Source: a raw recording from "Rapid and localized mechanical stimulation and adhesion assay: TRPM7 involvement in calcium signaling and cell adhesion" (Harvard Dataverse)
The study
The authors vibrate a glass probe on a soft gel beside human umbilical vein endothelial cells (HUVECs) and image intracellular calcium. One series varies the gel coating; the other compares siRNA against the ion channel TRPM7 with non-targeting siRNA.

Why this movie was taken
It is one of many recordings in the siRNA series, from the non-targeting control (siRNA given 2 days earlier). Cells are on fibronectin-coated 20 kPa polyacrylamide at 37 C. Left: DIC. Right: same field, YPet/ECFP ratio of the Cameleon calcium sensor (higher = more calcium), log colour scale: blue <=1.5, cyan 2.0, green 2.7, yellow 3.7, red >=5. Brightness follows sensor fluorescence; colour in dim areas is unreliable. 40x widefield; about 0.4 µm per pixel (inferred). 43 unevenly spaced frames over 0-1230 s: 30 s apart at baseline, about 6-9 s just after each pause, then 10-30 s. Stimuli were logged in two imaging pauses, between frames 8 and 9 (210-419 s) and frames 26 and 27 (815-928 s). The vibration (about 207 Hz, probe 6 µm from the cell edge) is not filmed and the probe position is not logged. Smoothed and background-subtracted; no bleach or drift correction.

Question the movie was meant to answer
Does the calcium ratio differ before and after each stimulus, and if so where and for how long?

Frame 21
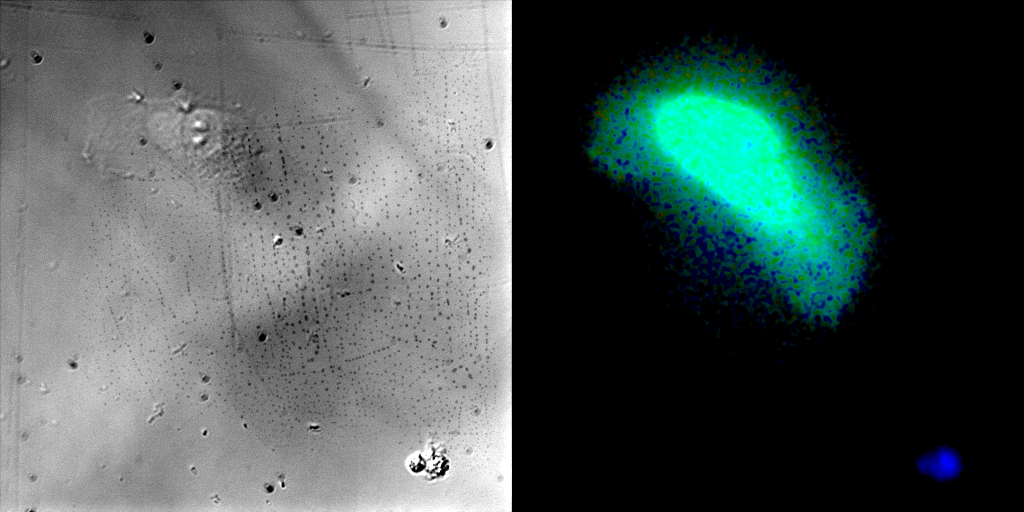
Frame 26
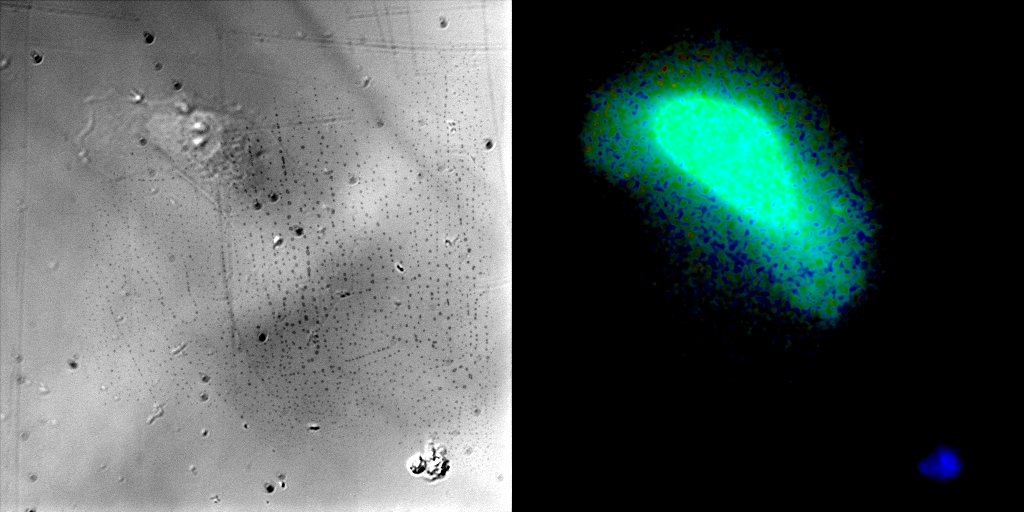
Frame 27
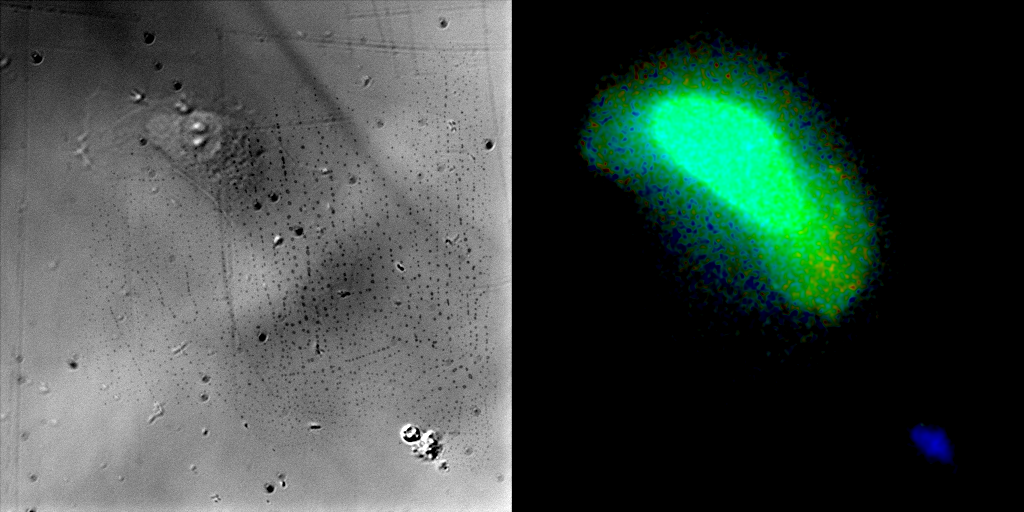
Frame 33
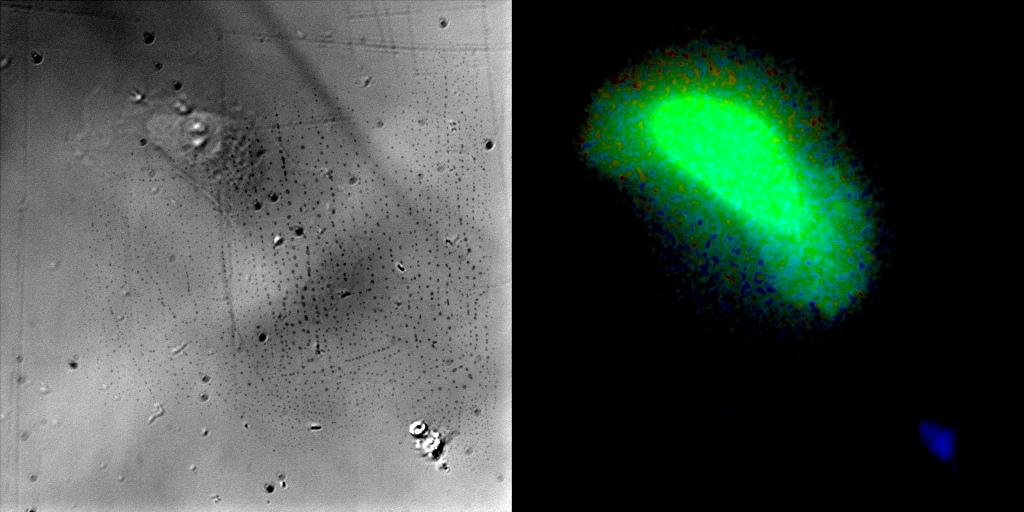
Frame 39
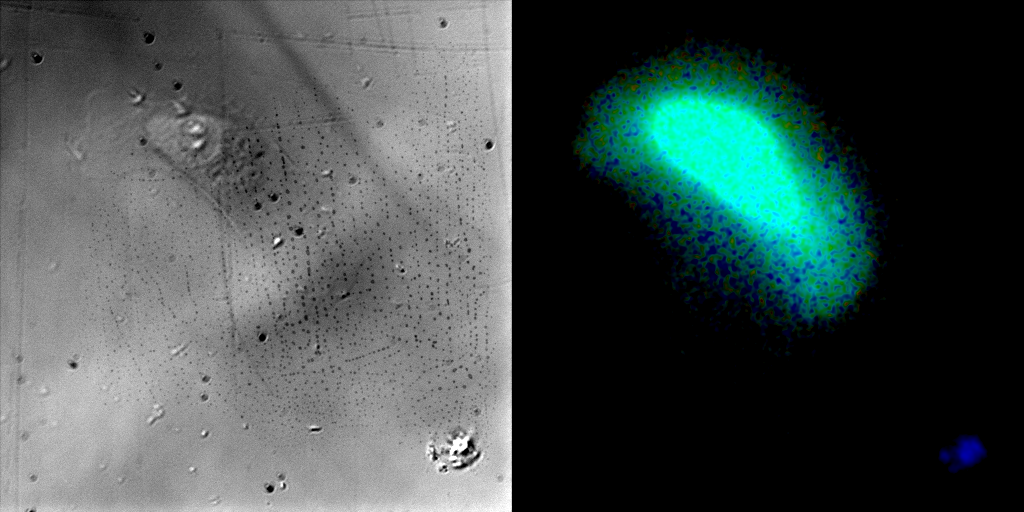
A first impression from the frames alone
The second calcium signal starts high in the extension, then the body fills as the extension declines and the gradient reverses. Seen: when imaging resumes, the extension is clearly higher (about 2.6-2.8) than the nuclear region (about 2.2). Over about 33 s the body rises to about 2.5 while the extension falls to 2.3-2.4. Opposite changes in one cell cannot come from lamp or uniform background error. Known: buffered calcium diffuses slowly over tens of micrometres, so regenerative release or IP3 spread usually carries such signals. Inference: a locally triggered signal spread away from the end that probably faced the probe. The onset is hidden, so a later independent release in the body is also possible.

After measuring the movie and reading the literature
Local calcium rise, then a delayed body rise
In one endothelial cell, calcium was already high at one tip when filming resumed after the second vibration, then fell there while the rest of the cell rose over about 20 to 30 seconds, too fast for these frames to show whether the rise travelled or started everywhere at once.

What cannot be tested comes first: the movie contains no drug test, hides the onset and does not log the probe, so cause and mechanism are inference. The claim covers one cell: clear after 1 of 2 stimuli, weak after the other, and seen in 0 of 5 other movies.

The observation itself holds. At 928 s the outer extension was 26-34% above its own baseline and most of the body 4-6%. By 961 s the extension was at 13-16% and the body at 18-26%, and all was near baseline by 1020-1050 s. Areas matched for brightness reverse too, with bootstrap intervals clear of zero at both times. The DIC image is steady during the reversal. The ratios come from smoothed, colour-coded frames, not raw channels; the matched areas make a processing origin unlikely but not impossible. The averaging into bins does not create the reversal, which is visible in the frames.

Did the signal spread? The signal summed over the area grew after imaging resumed, and diffusion alone fits poorly, so calcium was probably added in the body. Timing evidence is split. Measured above the 928 s level, all body regions reach half-rise at 937-939 s, and the far end gains most. Measured above baseline, half-peak runs from 929 s near the extension to 937 s at the head, and peaks and decays are ordered likewise. Synthetic fronts show that my lag test would usually catch 5-8 µm/s but not 12 µm/s or faster; simultaneous, 15 and 30 µm/s models fit equally. A slow front is therefore unlikely; a fast wave and simultaneous release cannot be separated. Endothelial waves reported elsewhere run at about 5-15 µm/s.

Is the body rise due to the stimulus? Probably, but two results count against it. The cell made a nearly uniform transient at 150 s before any stimulus. After the first stimulus the head had already risen by 425 s, dipped, then peaked in a single frame.

Among other movies, four began with a local or graded rise, weak in one; two of these decayed without clear fill, one reversed partly and late, one rose again at the same place, and a fifth hardly responded.

The source paper measured one circle near the probe. The nearest paper, the group's 2011 study, already divides such responses into local and global and ties global ones to entry, phospholipase C and store release. What remains is a time course in one cell, which fits that mechanism without testing it. Sub-second imaging through the vibration, with the probe at either end, would decide between wave and simultaneous release.

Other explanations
(a) Fast wave from the extension: included in the 0.65 and not separable from simultaneous release. For: ordered half-peak, peak and decay times; endothelial waves run at about 5-15 µm/s. Against: no lag in the added rise, which is largest at the far end.
(b) Coincident spontaneous body transient, or an intrinsic one advanced by the stimulus: about 0.25. For: the 150 s event without stimulus; body increments differ from uniform but the frame 6 event is also slightly head-weighted (0.16 against about 0.12-0.15). Against: body rises follow both stimuli, though the first is weak; one event in roughly 700 s of quiet time, where 30 s sampling could miss others.
(c) Calcium only diffusing out of the extension: about 0.05. Against: total signal grows, far end gains most, poor fit. Sensor non-linearity and unknown thickness weaken the total-signal argument.
(d) Artefact of display, background, haze, focus or lighting: about 0.05. Against: brightness-matched result and steady DIC, reciprocal channels under the display assumption. Raw channels were not available.

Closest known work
PMC3203865 (opened; nearest; HUVEC, vibrating probe on gel, Cameleon, 2011): global responses in 80% of controls, local in 20%; Fig 2 caption describes traces for close, middle and far regions; thapsigargin or U73122 gave mostly local responses; authors propose entry, then PLC/IP3, then store release. Same: cell, sensor, kind of stimulus, mechanism proposed. Left as new: only the time course in one cell, the near end falling while the far end rises and overtakes it. I found no text on this, but could not view the Fig 2 traces.
PMC6692577 (opened; arterial endothelium, TRPV4 agonist): local events, slow global rise, store-dependent waves at about 5-15 µm/s. Differs: drug stimulus, intact artery.
PMC4337650 (opened; human MSCs, laser tweezers): entry at about 20 s, store release at about 100 s in separate conditions; no IP3 change. Differs: cell, force, design.
PMC4422584 (opened): source paper, as above.
PMC3531288 (not opened, search listing): mechanically started waves along chains of endothelial cells; between cells.

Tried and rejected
- My first submission called the body rise nearly simultaneous. Withdrawn: the positive control shows the lag test misses fronts of 12 µm/s or faster, and own-peak half times are ordered along the axis.
- Locating the probe from DIC differences: lighting changes across the pause; no position found.
- Debris as ratio control: colour at the blue limit, uninformative.
- Diffusion-only model: poor fit.
- Thickness or background: not supported by brightness-matched areas; mimicking the frame 27 excess needs a local ECFP error of about 22% (7.6 of 34 display units).

